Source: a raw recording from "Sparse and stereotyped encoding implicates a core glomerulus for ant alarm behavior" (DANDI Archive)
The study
The authors image odour-evoked calcium signals in the antennal lobe, the brain's first smell centre, of living clonal raider ants (Ooceraea biroi). They ask how alarm pheromones are represented across glomeruli and how alike this is between individuals. The collection covers alarm pheromones, general odorants and a paraffin oil control in several ants.

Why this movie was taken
It is one trial of many, not chosen for what it shows. A worker 98-104 days into adulthood received the alarm pheromone 4-methyl-3-heptanol (12%) from 2.3 to 7.3 s. Olfactory sensory neurons express GCaMP6s, brighter when calcium rises; their axons end in the glomeruli. Right antennal lobe, two-photon; up is lateral, right is anterior, though the picture may be rotated or mirrored. Left panel: fluorescence, fixed contrast. Right panel: rise over the first two volumes, black 0% or less to white +150%; falls are not shown. Both are maximum projections of 8 of 33 planes (35-140 µm deep, 15 µm apart), so depth is lost. Forty volumes, about 1.2 s apart, 0 to 47.18 s; 0.385 µm per pixel. Sideways shifts were corrected, bleaching was not; movement or depth drift can cause speckle, patches or bright edges on the right.

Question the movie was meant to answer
Does fluorescence in the antennal lobe change around the odour pulse, and if so where, when and for how long?

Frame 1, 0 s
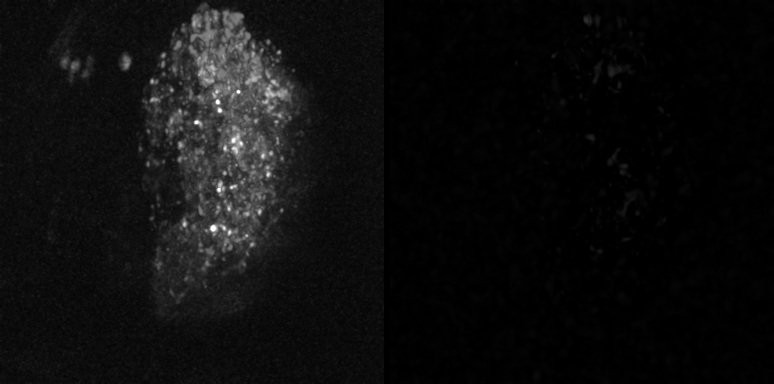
The antennal lobe is at rest, before any odour arrives. Olfactory sensory neurons send axons from the antenna into this lobe, where they end in glomeruli, small knots of synapses with projection neurons and local interneurons. In insects generally, axons sharing a receptor converge on the same glomerulus, so an odour becomes a spatial pattern of active glomeruli; clonal raider ants have roughly 500. When an odorant opens receptor channels, the neurons fire and calcium enters their terminals, brightening GCaMP6s. Only this sensory input is reported, not the interneurons or projection neurons.

Resting GCaMP6s already outlines the packed axon terminals, brightest toward the presumed lateral end and dimmer at the opposite, medial end. That difference may reflect axon density, expression or depth as much as calcium. The brightest puncta could be dense terminals or reporter aggregates, so they are not evidence of firing.

The change map is nearly black, with only faint scattered patches. This volume is part of its own baseline, so near-zero change is expected; the patches could be slight movement or spontaneous activity. At 2.3 s, 4-methyl-3-heptanol will test whether this alarm pheromone recruits a few glomeruli or many, and for how long.

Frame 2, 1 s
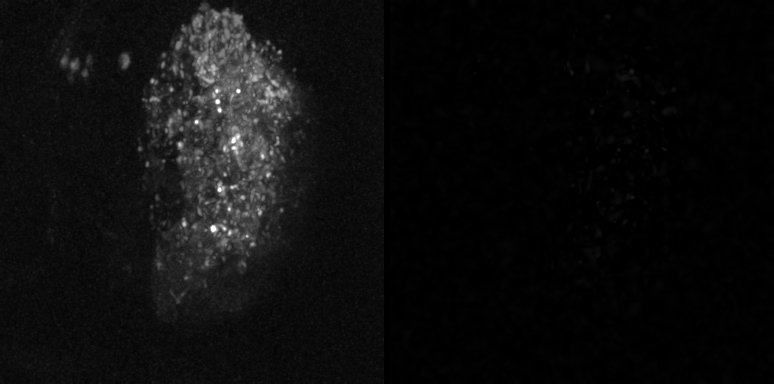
The sensory terminals are still at rest, about a second before the odour, and no glomerulus has switched on. The brightest puncta keep their places and approximate brightness, which fits steady, reporter-rich terminals or aggregates better than firing axons, although neither can be ruled out from two volumes.

The few faint patches seen on the change map at 0 s have gone, leaving only fine, scattered speckle. Because these two volumes together make the baseline, anything slightly brighter in the first must appear slightly dimmer in the second, and falls are not shown, so the loss of those patches is not evidence of a response ending. The fine texture between puncta also shifts a little, and a thin, branched process at the medial end is clearer, so the brain has probably moved slightly in depth. Sparse spontaneous firing could add to the speckle. This sets the noise level: odour-driven calcium entry should stand out as coherent, glomerulus-sized brightening that lasts across volumes.

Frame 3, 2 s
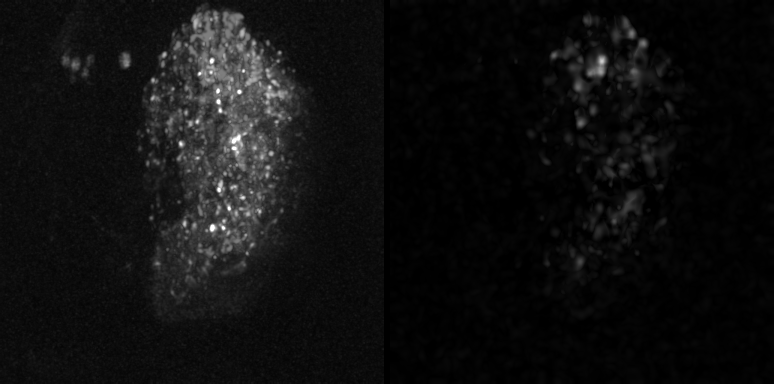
The sensory terminals have probably been displaced rather than driven by odour. This volume was taken at about 2.4 s, about 0.1 s after the odour was switched on, too soon for 4-methyl-3-heptanol to reach the antenna, open receptor channels and fill terminals across the lobe with calcium. In other recordings from this species, calcium responses were typically not yet detected in the first five volumes of a trial (PMC11265976). Even so, patches of increase now spread over much of the lobe, well above the earlier speckle, and the strongest, near the lateral end, has risen by about 100%.

The labelled structures themselves have changed. The strongest patch coincides with sharp puncta absent a second ago, while other places in the lobe dim, as expected when tissue shifts in depth. The first two volumes already differed slightly, so the brain was probably still settling before the pulse. Some rise is also built in, because this is the first volume outside its own baseline. A similar step occurs at this same volume in two other trials from this ant, one with a different alarm pheromone, so scan start-up or the air valve is a likelier cause than a response to this odorant. A real response should build up over the coming volumes within one glomerulus-sized area.

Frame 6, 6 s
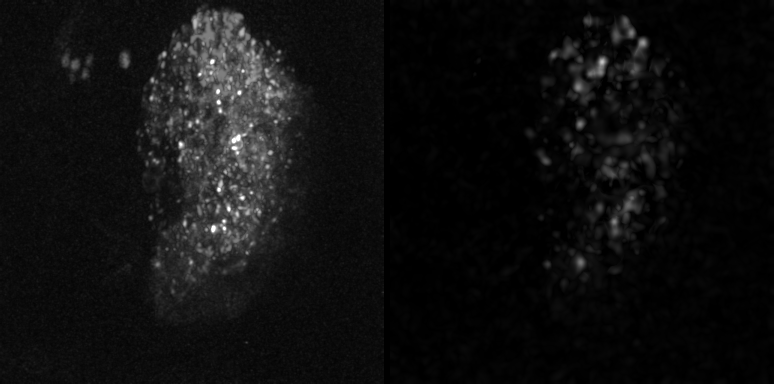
The sensory terminals show no clear wave of calcium entry, although the odour valve has been open for about four seconds. The patches that appeared at 2 s hold their places, but the strongest, near the lateral end, has fallen slightly rather than grown. Odour-driven terminals should brighten further after onset as GCaMP6s reports accumulating calcium; an abrupt step that then stays level fits a lasting depth shift better. It is still early, because delivery of the odour takes time and responses in this species are typically detected only after the first five volumes (PMC11265976).

A few changes do grow. An elongated band in mid-lobe appeared by 4 s and persists. A compact spot toward the medial end, already present at 2 s, has strengthened from about 35% to 58%. A small spindle of terminals at the presumed posterior edge of the lobe, almost unchanged at 2 s, rises to about 30% by 6 s. These are the best candidates for terminals driven by the alarm pheromone, but continued drift could produce them too. A response may also be confined to few glomeruli, perhaps between the sampled planes. Growth over the next volumes, in a place that does not follow the general movement, would favour calcium.

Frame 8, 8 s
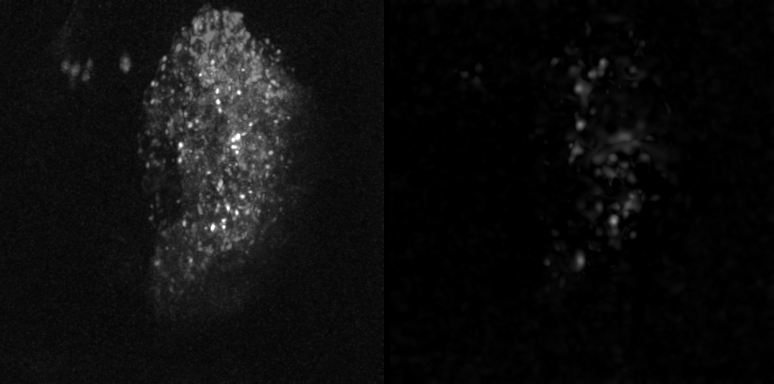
The sensory terminals still give no clear odour response; the brain has probably moved again just after the pulse ended. Lateral patches stay almost unchanged until about 7 s, then many shrink or vanish by 8 s, about one second after 4-methyl-3-heptanol stops, and fluorescence across the lobe falls by about 6%. Small labelled bodies outside the lobe shift while many bright puncta inside hold their places, and some sharp lateral puncta fade, so the tissue has probably deformed or changed depth. GCaMP6s usually decays over a second or more, making such a wholesale one-volume loss less typical of terminals clearing calcium.

Two places do not share this fall. The mid-lobe band broadens slightly by 7 s and strengthens by 8 s, although its streaked shape could equally be axons brought into a sampled plane. The spindle of terminals at the posterior edge continues a gradual climb, from about 31% at 6 s to 42% at 8 s. That steady rise through the end of the pulse is what delayed calcium entry would look like, but slow drift next to a bright punctum could imitate it.

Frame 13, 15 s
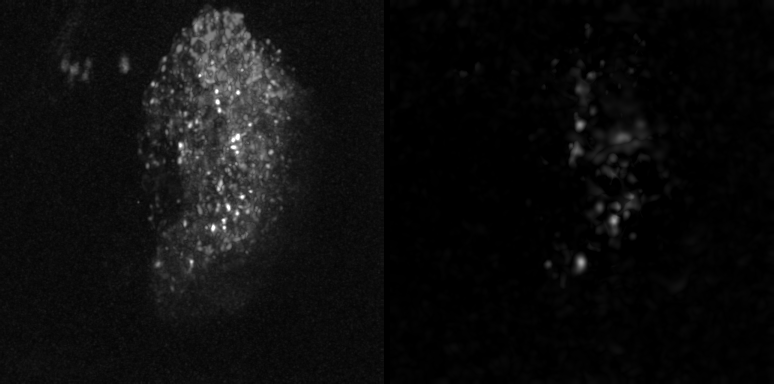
A small group of sensory terminals at the posterior edge of the lobe has the time course that an odour response could have. Its signal climbs gradually from about 42% at 8 s to about 65% at 11-13 s, then is slightly lower at 15 s. The same spindle brightens in the raw fluorescence without jumping to a new position. In related recordings the response peak is taken between about 10 and 16 s (PMC11265976), so this timing suits a late response. Drift remains a serious alternative: the spindle is only about 6 by 4 µm, it was already labelled at rest, and another trial of the same odour in this ant shows no such gradual climb there.

Elsewhere movement dominates. The mid-lobe band changes shape but keeps roughly the same strength: it is broad at 10 s, split into streaks by 13 s, and more compact at 15 s. Persistence alone does not exclude calcium, since another alarm pheromone kept one glomerulus bright in this ant for more than half a minute, but changing streaks fit axons slipping through a sampled plane. Lateral patches dim at 11 s, partly return by 13 s and weaken again. At 10 s a faint V-shaped structure flashes outside the lobe together with spots at the medial end, then fades, as expected if tissue briefly shifts. The compact medial spot strengthens further, but it began with the 2 s step, so slow depth drift remains its likeliest cause.

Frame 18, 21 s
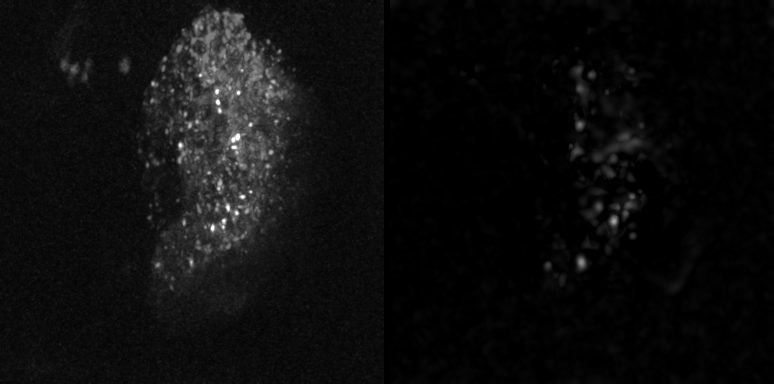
The small group of sensory terminals at the posterior edge of the lobe is losing its signal, from about 55% at 15 s to about 30-35% by 21 s. This slow fall, after a gradual rise that began during the pulse, is compatible with terminals clearing calcium about 14 seconds after 4-methyl-3-heptanol stopped. The brain is moving at the same time, so drift out of a sampled plane cannot be excluded.

Most other signals behave like displaced tissue. A cluster of spots toward the medial end strengthens slightly at 16 s and then stays almost level. The mid-lobe band changes shape from volume to volume without a clear decline, and the compact medial spot dims at 16-17 s, then partly recovers.

Tissue outside the lobe supports that reading. At 16 s the faint V-shaped structure seen briefly at 10 s returns, stronger, beyond the medial end, where no glomeruli are evident, while labelled bodies outside the lateral half and small spots at the medial end brighten with it. These fade again by 21 s, some almost completely and the V more slowly. Brain movement, probably including depth, could change these separate places together; odour-driven firing of sensory terminals would not readily do so.

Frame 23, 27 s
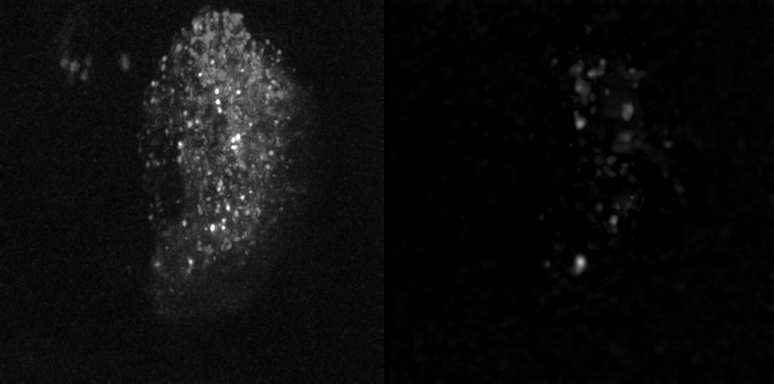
A small group of sensory terminals probably fires at about 24 s. A compact oval spot, about 6.5 by 4 µm, between the mid-lobe band and the lateral end rises to about 90% within one volume, then falls to roughly half that by 27 s. This fast rise and slower fall is what GCaMP6s shows after a brief burst of firing. In the raw fluorescence an oval ring of fine terminals brightens in place, and neighbouring lateral patches barely change, so whole-brain movement explains it less well. Local deformation remains possible. Starting nearly 17 s after 4-methyl-3-heptanol stopped, it is more likely spontaneous activity in one glomerulus, or part of one, than an odour response. In another trial of this ant, a similar spot within about 3 µm lit up at an unrelated time, about 44 s, which fits spontaneous firing.

Elsewhere, the medial cluster weakens, the mid-lobe band dims a little, and the V-shaped structure outside the lobe fades by about 23 s, consistent with tissue drifting back. The spindle at the posterior edge, which had risen during and after the pulse, is almost back to its resting level by 27 s. The brightest medial spot does the opposite, strengthening to about 90-120% at 22-27 s, so it still does not resemble a brief calcium transient.

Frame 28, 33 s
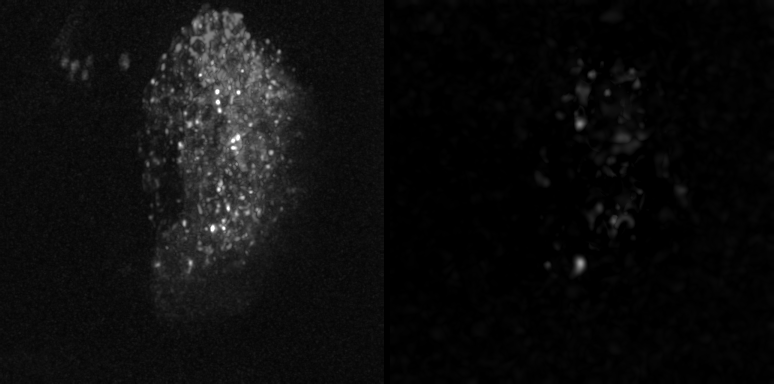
The small group of sensory terminals that probably fired at 24 s finishes clearing its calcium. The oval spot between the mid-lobe band and the lateral end dims stepwise from 27 s, is barely visible by 30 s and has essentially gone by 31 s. A rise within one volume followed by decay over about seven seconds strengthens the case for calcium, with some firing perhaps continuing after the first burst. Its timing still points to spontaneous activity rather than 4-methyl-3-heptanol, which stopped about 17 s before it began.

Nothing else in this interval follows that course. The mid-lobe band widens at 28 s and again at 31 s, then weakens, while a thin arc forms beside the medial cluster by 31 s. A curved rim is more like displaced tissue than a filling glomerulus. At 33 s the band, the medial cluster, many lateral patches and the brightest medial spot all dim together, and the lobe looks more like its resting picture than at any time since about 12 s. Such a joint fall in separate places fits tissue moving briefly back toward its starting position, and ties even the brightest medial spot to slow depth drift.

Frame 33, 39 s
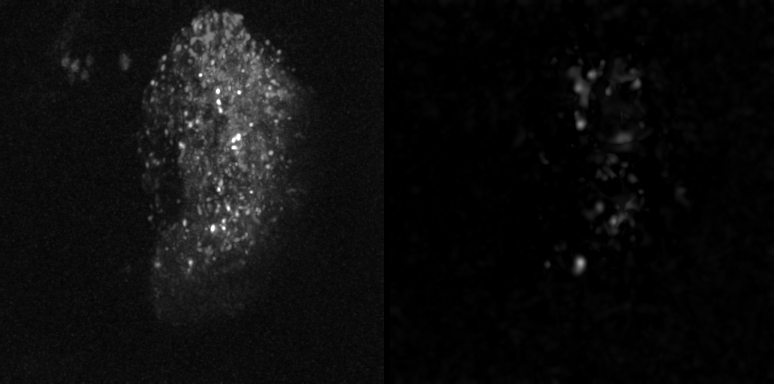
The sensory terminals show no new brief calcium event, and nothing links the remaining signals to 4-methyl-3-heptanol, now off for more than 30 seconds. The group that probably fired at 24 s stays quiet, so that burst has not been repeated.

The changes that do occur are mostly back-and-forth ones. The patches that dimmed together at 33 s return by 34 s. The thin arc beside the medial cluster breaks up by 34 s into small spots that then waver. The mid-lobe band is broad at 34 s, weaker at 35 s, broad again at 38 s and compact at 39 s. An elongated lateral patch dims at 38 s and brightens at 39 s. GCaMP6s could follow repeated firing, but these shape changes, with resting puncta largely in place, fit slight tissue movement through the sampled planes better. A patch near the lateral end, weak until 30 s, stands at about 50% by 34-35 s and then fades only a little. With no rapid decay, it too is more likely drift than a burst.

The brightest medial spot stays near 80-105%, well above its level during the pulse, half a minute after the odour stopped. Sustained firing there cannot be excluded, but a reporter-rich structure displaced relative to the baseline remains more likely.

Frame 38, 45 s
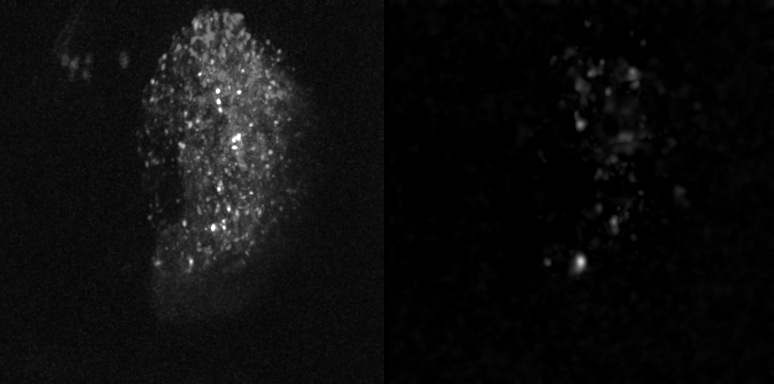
The sensory terminals show no new calcium event, so the trial is ending without a clear response to 4-methyl-3-heptanol. The group that probably fired at 24 s stays quiet. The mid-lobe band spreads into streaks at 40-41 s, becomes compact at 42 s and is weaker by 44-45 s, continuing the wavering that fits axons slipping through a sampled plane better than one burst clearing. The medial cluster loses some of its strands by 45 s, perhaps as the tissue drifts slightly.

The brightest medial spot still has not decayed, almost 38 seconds after the odour stopped. A reporter-rich structure displaced from its baseline position remains likelier than sustained firing.

This does not show that the ant failed to detect the pheromone. Published work in this species reports that alarm pheromones activate only a small fraction of the roughly 500 glomeruli (PMC11265976). Here, a similarly sparse response could lie between the displayed planes, be hidden by the step in tissue position near odour onset, or be the weak, slow signal that rose and fell at the posterior edge of the lobe.

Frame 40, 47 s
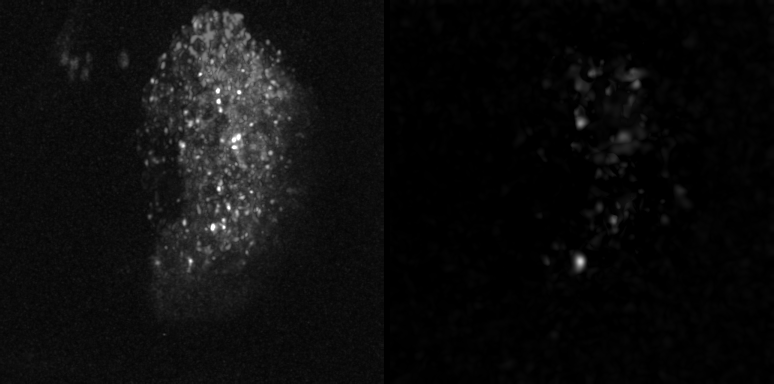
The sensory terminals end the recording much as they were at 45 s, with no new calcium event. The mid-lobe band splits into two slanted streaks at 46 s, then becomes a blurred, rounder patch at 47 s. A small spot beside the brightest medial spot almost vanishes and partly returns. These reversals are no larger than earlier wavering and fit slight tissue movement. The brightest medial spot persists 40 seconds after the pulse, which still favours a displaced, reporter-rich structure over sustained firing.

Over the whole trial, only one change rose and decayed as sharply as a GCaMP6s burst: the probable spontaneous firing at 24 s, too late to tie readily to 4-methyl-3-heptanol. A second, slower one is the spindle of terminals at the posterior edge, which rose from about 5 s, peaked at 11-13 s and was near rest by 27 s. Its timing suits a delayed odour response, but tissue drift could also explain it. The mid-lobe band, which appeared by 4 s and never cleared, is a weaker candidate. Examining individual planes, repeated odour trials and paraffin oil controls could separate these possibilities.

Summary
In the ant's antennal lobe, olfactory sensory axons end in glomeruli. When an odorant opens their receptor channels, the neurons fire, calcium enters the terminals and GCaMP6s brightens. Only this sensory input is reported.

The terminals were at rest at 0-1 s. Scattered increases appeared over much of the lobe by 2.4 s, just after 4-methyl-3-heptanol was switched on. They stayed roughly level until about 7 s, and many lateral ones vanished by 8 s. The abrupt steps, puncta that came and went, and shifts in labelled bodies outside the lobe point to brain movement, although calcium could be mixed in. A mid-lobe band appeared by 4 s and wavered to the end. A compact medial spot appeared with the 2.4 s step, grew during and after the pulse, and persisted. A small spindle of terminals at the presumed posterior edge rose gradually from about 5 s, peaked near 65% at 11-13 s and was near rest by 27 s. A V-shaped structure outside the lobe flashed at 10 s and returned from 16 to 23 s, fitting further drift. At 24 s a small group of terminals probably fired, and its calcium cleared by about 31 s. At 33 s many patches dimmed together for one volume, again like movement.

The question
This movie answers the question only partly. Fluorescence did change around the pulse: patches spread across the lobe at 2.4 s, remained at 6 s, and were much reduced laterally by 8 s. Movement is the likelier cause of most of them. The first of these volumes came only about 0.1 s after onset, the patches did not grow during the pulse, and a similar step occurs at the same volume in two other trials of this ant, one with a different pheromone. Responses in this species are typically detected only after the first five volumes (PMC11265976). In this same ant, 6-methyl-5-hepten-2-one made one glomerulus, about 11 by 9 µm, brighten from about 7 s and stay bright to 47 s. A real response can therefore start late and outlast the pulse, and nothing as strong or as large appears here. The posterior-edge spindle (about 5 to 27 s) has the most suitable timing, but it is small, it overlaps in time with tissue drift, and another trial of the same odour did not repeat it. The mid-lobe band (from 4 s to 47 s) is a weaker candidate. No glomerulus can be assigned a clear pheromone response.

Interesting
1. The oval spot at 24 s rose to about 90% within one volume and decayed by about 31 s. It is probably spontaneous firing in one glomerulus, or part of one: in another trial of this ant a similar spot within about 3 µm lit up at about 44 s. I am fairly confident that it is calcium, less so of its cause. Odour-free recordings of the same plane, with faster sampling, would show whether it recurs.

2. The tissue apparently shifted near both odour onset and offset. The onset step recurs in this ant's other two trials examined, and the first two volumes already differed, so settling at scan start or the air valve is likelier than a reaction to the alarm pheromone. The offset shift did not recur in those trials, so coincidence cannot be excluded. Paraffin oil trials with the valve opened at different times, and a calcium-insensitive label in the lobe, would separate these.

3. The brightest medial spot began at the 2.4 s step, kept strengthening until about 25 s and lasted to 47 s, about 40 s after the pulse. It is probably a displaced, reporter-rich structure, because much of its course follows the drift of the rest of the lobe; sustained firing is less likely. Tracking it through individual planes against a calcium-insensitive marker, then silencing sensory firing, would test this.

